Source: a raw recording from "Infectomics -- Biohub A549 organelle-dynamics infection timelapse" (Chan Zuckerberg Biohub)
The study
Live A549 human lung adenocarcinoma cells carrying fluorescent reporters are imaged in 3D over time on Mantis, a label-free and light-sheet microscope, to follow organelles with or without flavivirus. With this marker the archive holds 45 dengue fields (five wells) and 9 uninfected control fields (one well).

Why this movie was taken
It is one field of the dengue condition (MOI 5), not chosen for its content. Left panel: light-sheet fluorescence, green = TOMM20 (mitochondria), magenta = pAL40 (viral infection reporter). From general knowledge, not the record, such sensors are anchored in the endoplasmic reticulum and enter the nucleus if cut by the viral protease. Right panel: label-free phase of the same field, one plane. 67 frames, 30 min apart, 4 to 37 h after infection (taking the archive's time as that of the first frame); 0.227 µm per pixel. Fluorescence is a projection that may not span whole cells; gamma 0.7, fixed contrast, bright parts can saturate; no bleaching, drift or focus correction. Frames 44, 46, 55, 59, 62 and 64 are black (empty); green is missing in frame 21, and phase in many frames between 2 and 57.

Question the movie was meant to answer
Do the reporter's distribution, the mitochondria and cell shape change over this period, and if so when and in which cells?

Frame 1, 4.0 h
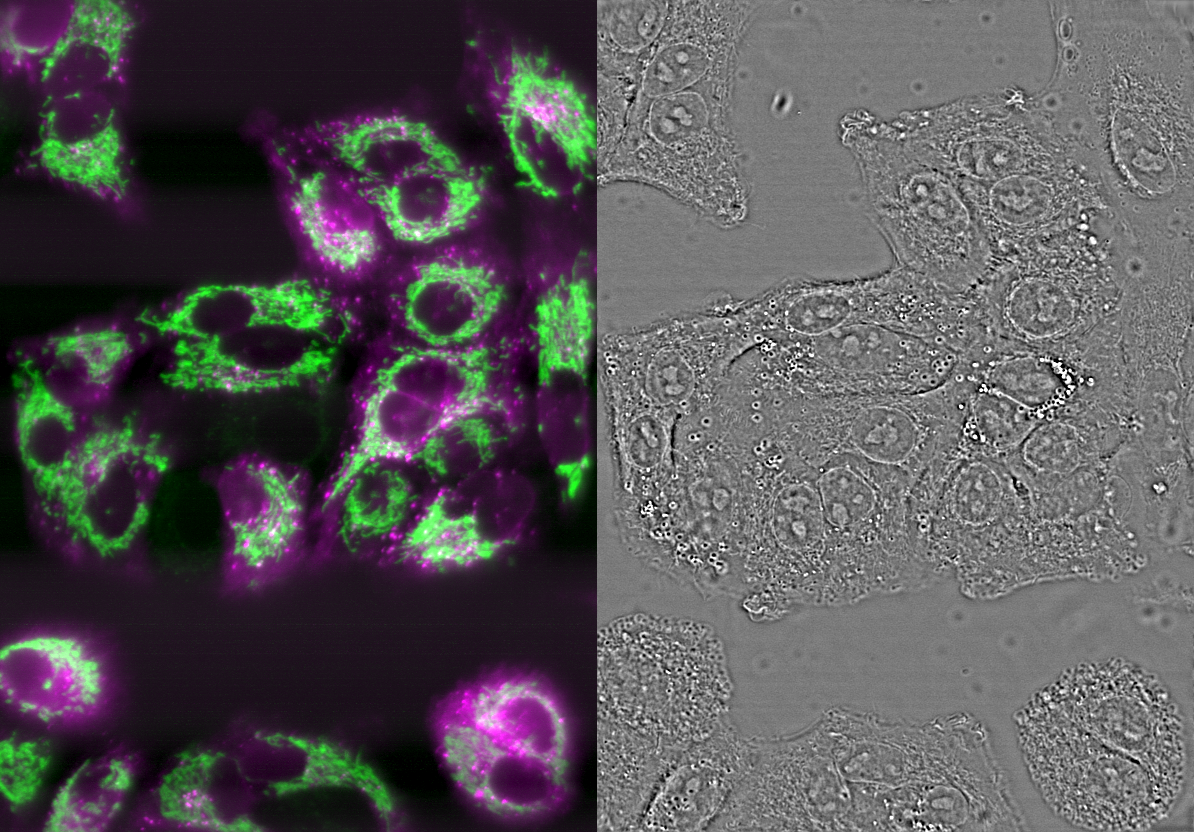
A549 cells, an epithelial line from human lung adenocarcinoma, grow here as flat, adherent islands with open edges. TOMM20, a receptor of the outer-membrane import complex, marks mitochondria, which microtubules spread and which fusion and fission continually remodel. Dengue virus enters by endocytosis and translates its RNA into a polyprotein at the ER, where it also builds replication compartments. Its NS2B-NS3 protease cuts that polyprotein, and if pAL40 works like similar sensors, it would also free the reporter to enter the nucleus. The experiment asks which cells make that switch, and whether mitochondria and cell shape change with it.

At 4 h most cells look healthy: mitochondria form dense tubular networks around the nucleus, and phase shows flat cells with smooth nuclear outlines and clear nucleoli. Most nuclei are darker than their cytoplasm in the reporter channel, with pAL40 in haze and puncta outside, so protease activity is not evident there. A few nuclei carry overlying signal, including the upper one in a bright, granular pair apart from the main island; phase shows a boundary between these two nuclei, so they probably belong to two abutting cells. Cytoplasm above or below the nucleus could explain the signal. Expression varies, and some cells carry almost no label, so they cannot report infection. Refractile granules, probably lipid droplets or vesicles, already crowd one central binucleate cell, so they are not by themselves a sign of infection.

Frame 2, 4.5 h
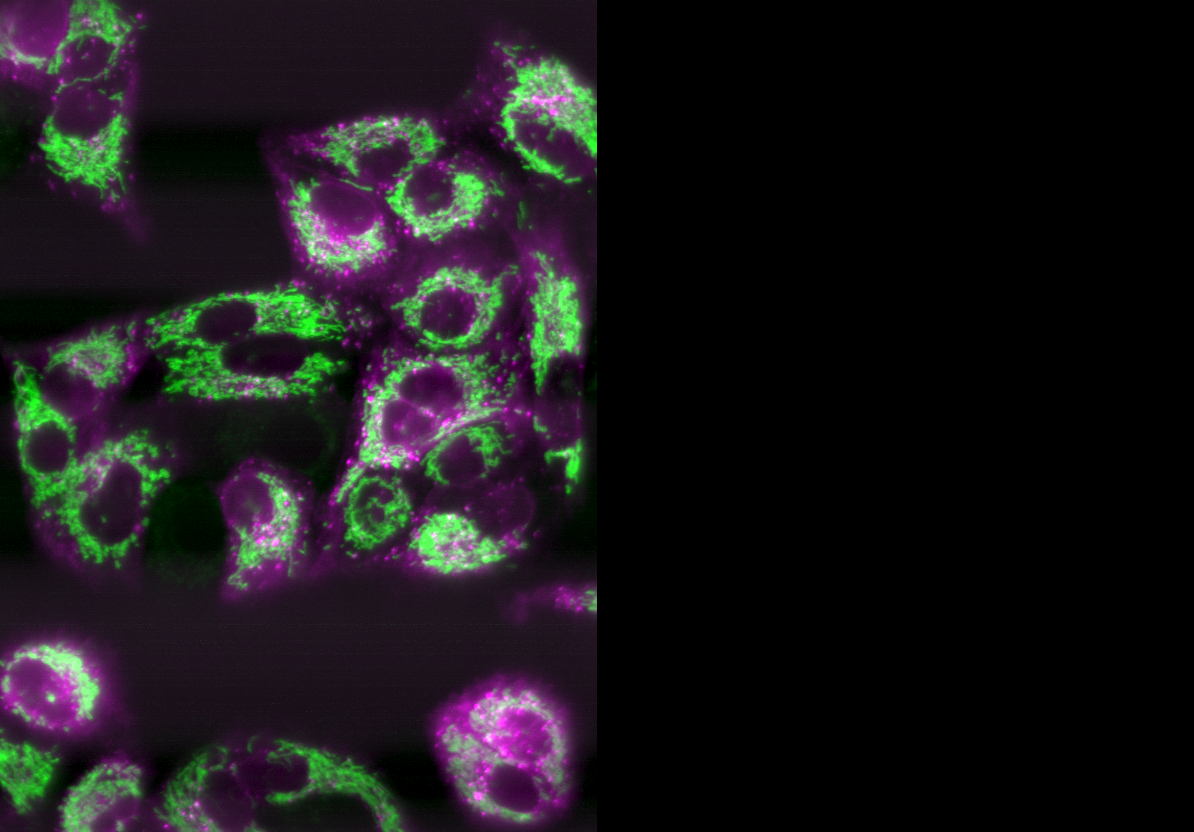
The cells keep remodelling their mitochondria while holding them in the same perinuclear territories, which is ordinary turnover and transport rather than a visible response to virus. TOMM20 tubules have shifted within each network over half an hour, but most remain elongated and interwoven, with no general fragmentation or collapse. Some of the apparent rearrangement may come from a slightly different depth being sampled.

pAL40 still shows no clear nuclear switch. It outlines several nuclei faintly and marks the line where two nuclei press together in a central cell, as expected if the reporter sits in ER membrane, which is continuous with the nuclear envelope. In the bright pair apart from the island, the upper nucleus is covered by granular signal and the lower stays dark. The cover is uneven and punctate, as overlying cytoplasm would be and a filled nucleus would not; because these look like two cells, the difference between them says nothing about sharing of freed reporter. Phase is missing, so finer changes in cell shape cannot be judged.

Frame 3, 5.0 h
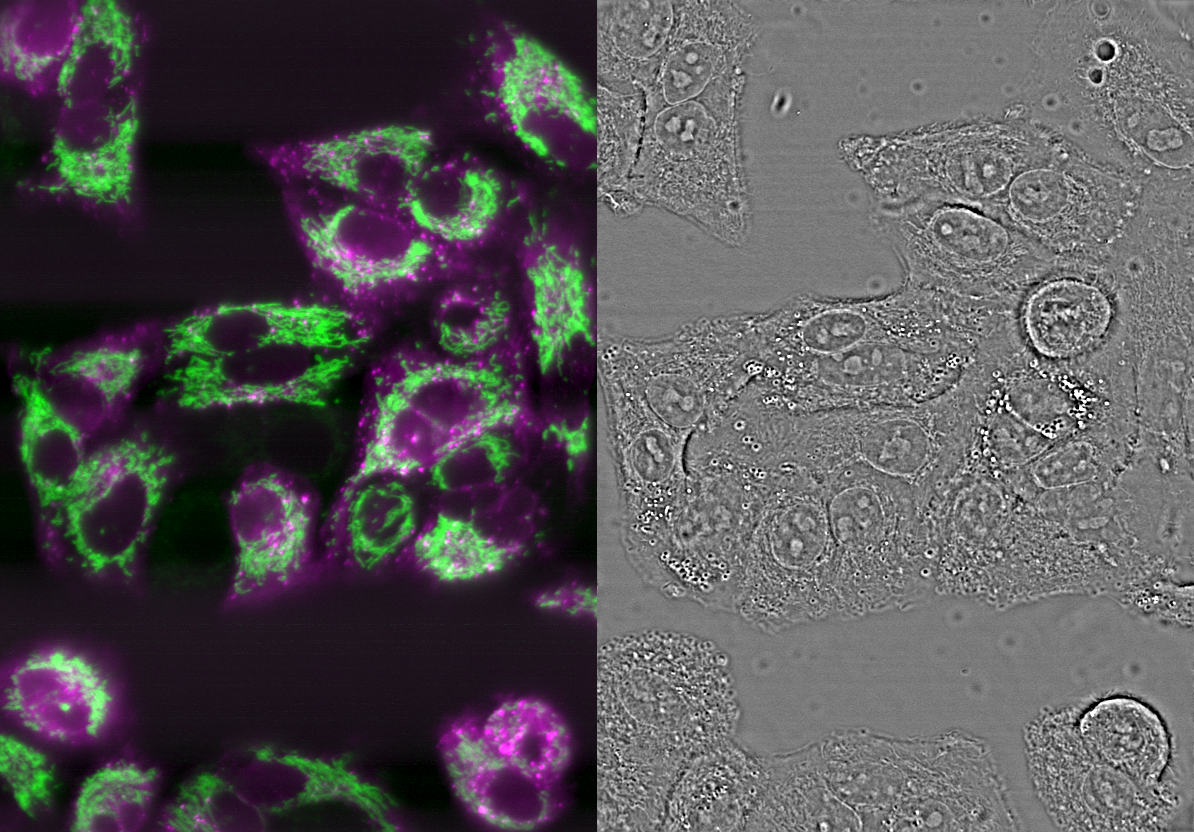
Two cells have rounded up, most likely entering mitosis. In the middle of the island, one cell's broad TOMM20 ring at 4.5 h has drawn into a smaller, sparser one, and phase now shows a sharply bounded sphere among flat neighbours. Dividing cells round up as cortical actomyosin tightens and adhesions weaken; the central gap free of mitochondria would then hold chromosomes and spindle. Early death or detachment is possible, but the mitochondria still look tubular, and two daughters would settle it. The sparser label may partly reflect a taller cell being incompletely sampled.

The second is the upper cell of the bright pair apart from the island: phase shows a rounded body beside a neighbour that stays flat with a clear nucleus, so the two are separate cells at different stages. The rounded one carries pAL40 in coarse puncta around a dark central slot, which could be its chromosomes excluding a membrane-bound reporter. Elsewhere networks persist and no nuclear switch is evident, so neither rounding can be attributed to virus.

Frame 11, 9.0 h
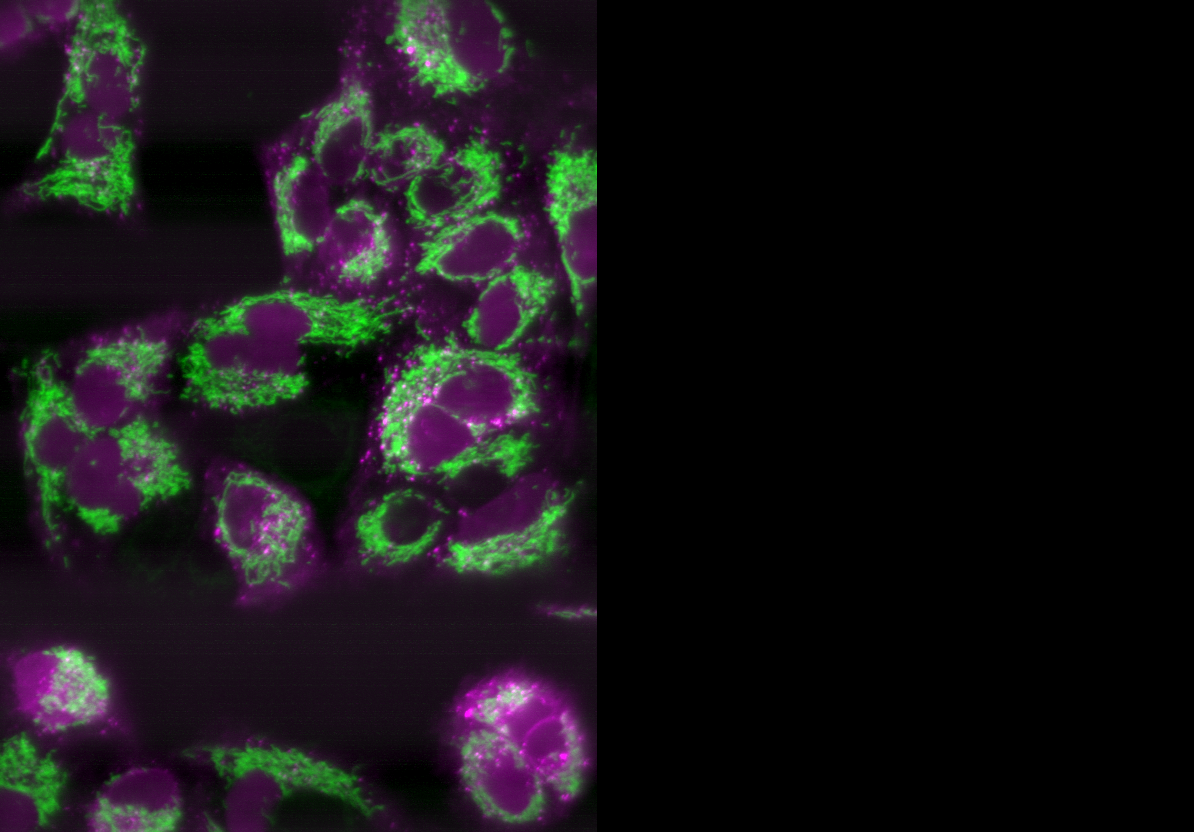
Many labelled cells are moving pAL40 into their nuclei, the first field-wide sign consistent with viral protease activity. The paired nuclei in the middle of the island stay dark to 7.5 h, begin to fill by 8.5 h and are smoothly filled at 9 h, brighter than nearby cytoplasm, as expected of freed reporter rather than overlying ER. Filling also appears in the left-hand cluster and in newly divided cells. Some nuclei, including several in the upper island, remain dimmer, which argues against a purely optical cause. Nuclei in three uninfected fields, all from one well, stay dark at the same hour, while a second dengue well also begins to fill, so spontaneous leakage or sampling depth is an unlikely explanation.

Cells also keep dividing: the central sphere at 5 h became two daughters by 5.5 h, confirming mitosis, and they have since spread and rebuilt perinuclear networks. The rounded cell of the bright pair divided too, leaving two flat nuclei in its place by 6 h beside its undivided neighbour. Two upper-island cells and a nearly unlabelled one follow. Mitochondria remain tubular, so nuclear filling precedes any obvious mitochondrial damage.

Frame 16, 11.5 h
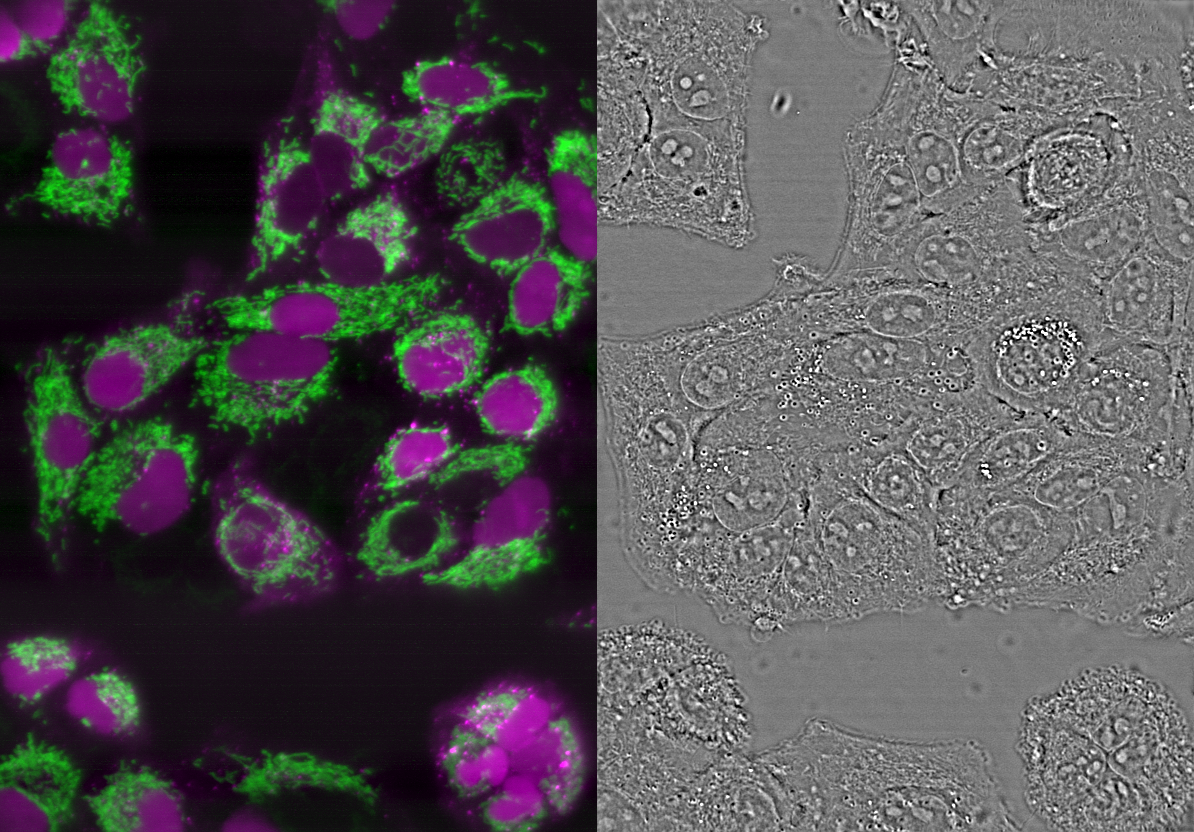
A binucleate cell in the island divides three ways, and pAL40 quickly returns to its daughters' nuclei. Its two nuclei are still filled at 10 h. By 10.5 h the cell has drawn in and the nuclear fill is gone, as expected when the envelope breaks down and soluble reporter disperses. Three compact cells follow at 11 h, each with a filled nucleus by 11.5 h. Extra centrosomes in a binucleate cell probably built a multipolar spindle; nothing ties this to dengue. In phase, one daughter holds a dense share of refractile granules.

The lower-left cell divides in two over the same hour, with similar nuclear refilling. In the bright cluster apart from the island, the lower cell loses its nuclear outline at 10 h and leaves two filled nuclei by 11 h; the cluster now holds four nuclei from two separate divisions. An upper-island cell has just rounded, its TOMM20 network drawn in and sparse.

Non-dividing cells, including the elongated one, also brighten in the nucleus, so mitosis alone does not explain the signal. Several nuclei stay dim. This fits spreading protease cleavage, since nuclei in uninfected fields remain dark at this time. Mitochondria are still tubular and cells are still spread.

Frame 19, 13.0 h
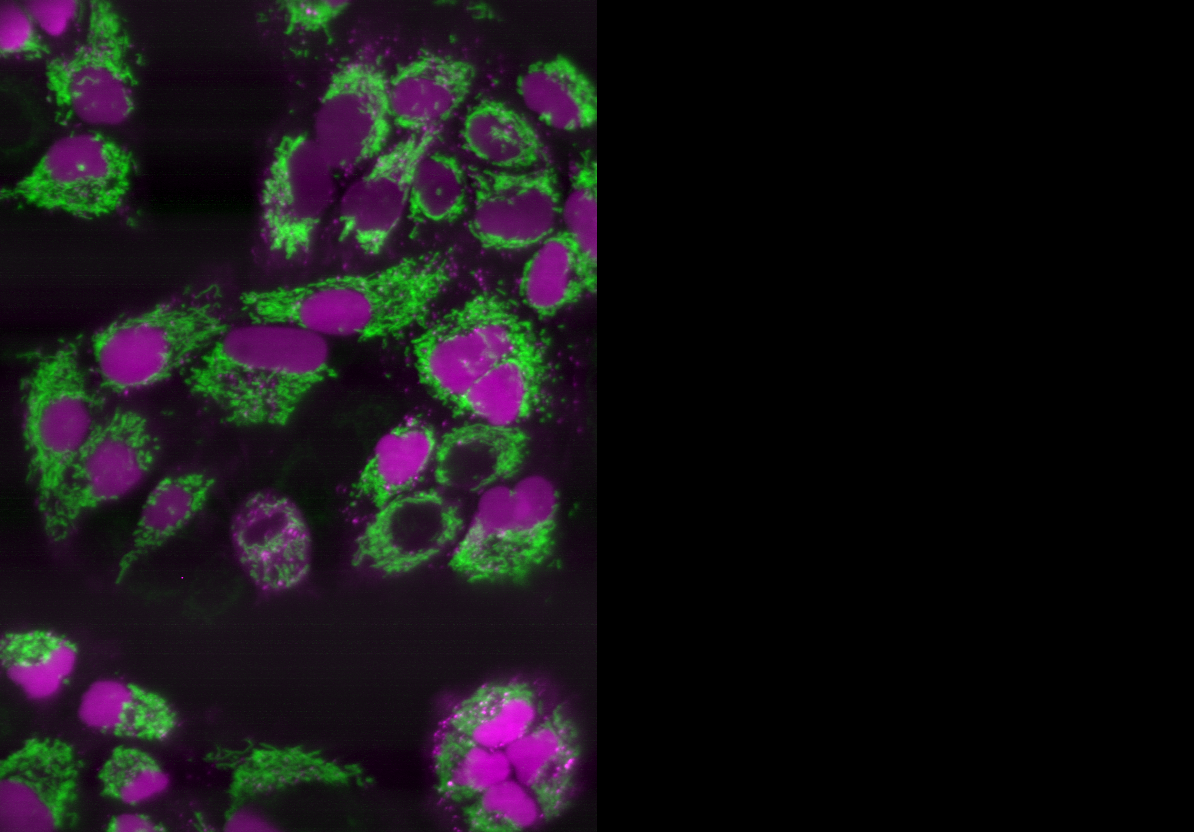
Cells that already hold pAL40 in their nuclei still divide, so whatever frees the reporter has not stopped the cell cycle. A left-side island cell has a filled nucleus at 12 h. By 12.5 h it has rounded in phase and lost that nuclear contrast, and by 13 h two smaller daughters have refilled nuclei. This repeat supports soluble reporter that disperses at envelope breakdown and is reimported, though it cannot tell cleavage from leakage.

The rounded upper-island cell divides by 12 h, and its daughters rebuild TOMM20 networks around moderately filled nuclei. A cell near the lower edge also rounds and divides. The pAL40-rich cell at the island's lower margin has now contracted and lost its nuclear fill, probably entering mitosis, but phase is missing.

Two sister nuclei from the three-way division lie pressed together; regrouping or incomplete cytokinesis would both fit. Two neighbours keep dark nuclei, so the response remains uneven. Non-dividing cells keep tubular mitochondria, without general fragmentation.

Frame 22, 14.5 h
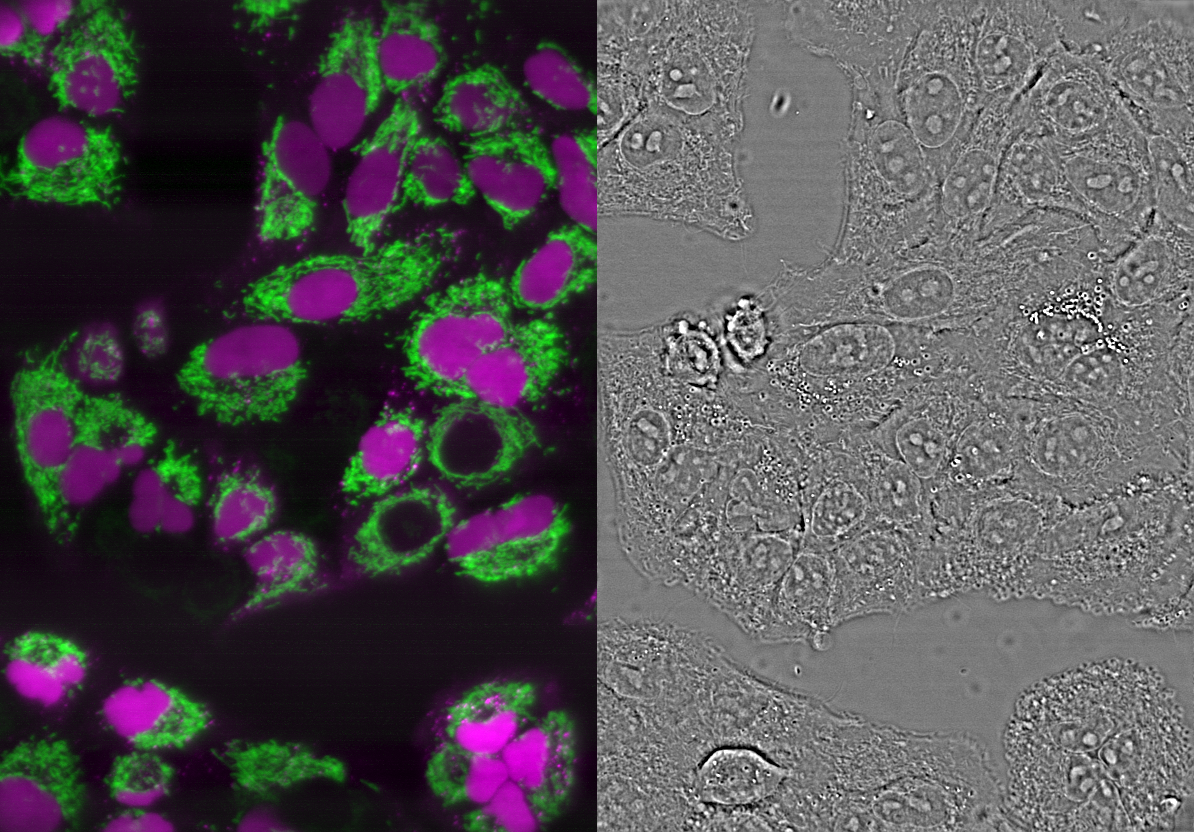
The pAL40-rich cell at the island's lower margin was indeed in mitosis: it is two cells by 13.5 h, whose nuclei regain reporter by 14.5 h as TOMM20 networks re-form around them. A left-side cell still has a filled nucleus at 13.5 h. At 14 h pAL40 is spread through its elongated body, and at 14.5 h two small, blebbed, refractile bodies lie near its place. Division is likely, since nuclear envelope breakdown would release the reporter and cortical blebbing is common in cytokinesis. But the bodies are small and their nuclei have not refilled, so apoptosis is possible; respreading would decide.

Upper-island nuclei that were dim now carry more pAL40, so the rise keeps spreading, while two neighbours with healthy TOMM20 rings still exclude it. The two left-side daughters born by 13 h have nuclei that were compact then but lobed from 13.5 h, one with a small bud on a neck. Lobing so soon after division suggests an uneven rebuilding of the nucleus or pressure on a soft new envelope. Returned phase shows most cells flat with clear nucleoli, and mitochondria remain tubular, so nuclear reporter still has no obvious general cost to cell shape.

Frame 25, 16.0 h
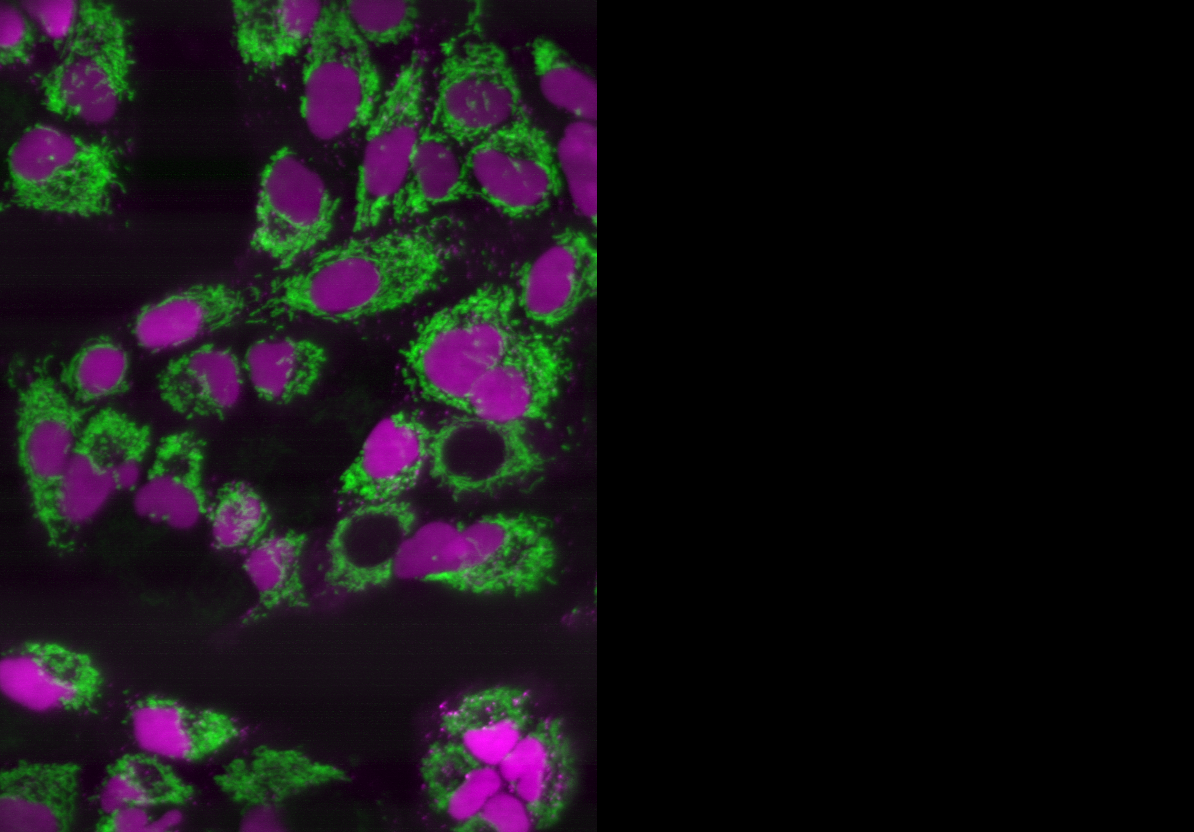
The two blebbing bodies were newborn daughters, not dying cells: by 15 h they have flattened in phase, regained pAL40 in their nuclei and ringed them with TOMM20 tubules, which settles the doubt left at 14.5 h.

Their large neighbour then passes through mitosis within about 1.5 h. At 15 h its nuclear reporter has spread through a still-broad cell, so envelope breakdown probably precedes full rounding. By 15.5 h it is a sphere with a central band resembling a metaphase plate, and fine retraction fibres still tie it to the substrate. Its mitochondria are now short, separate rods, as expected when mitotic kinases activate the fission protein Drp1; this temporary fragmentation need not be viral damage. Two daughters with refilled nuclei appear by 16 h, their mitochondria already regrouping.

Elsewhere networks stay tubular, and two cells still exclude pAL40 from their nuclei. They may be uninfected, or simply cleaving or leaking less reporter.

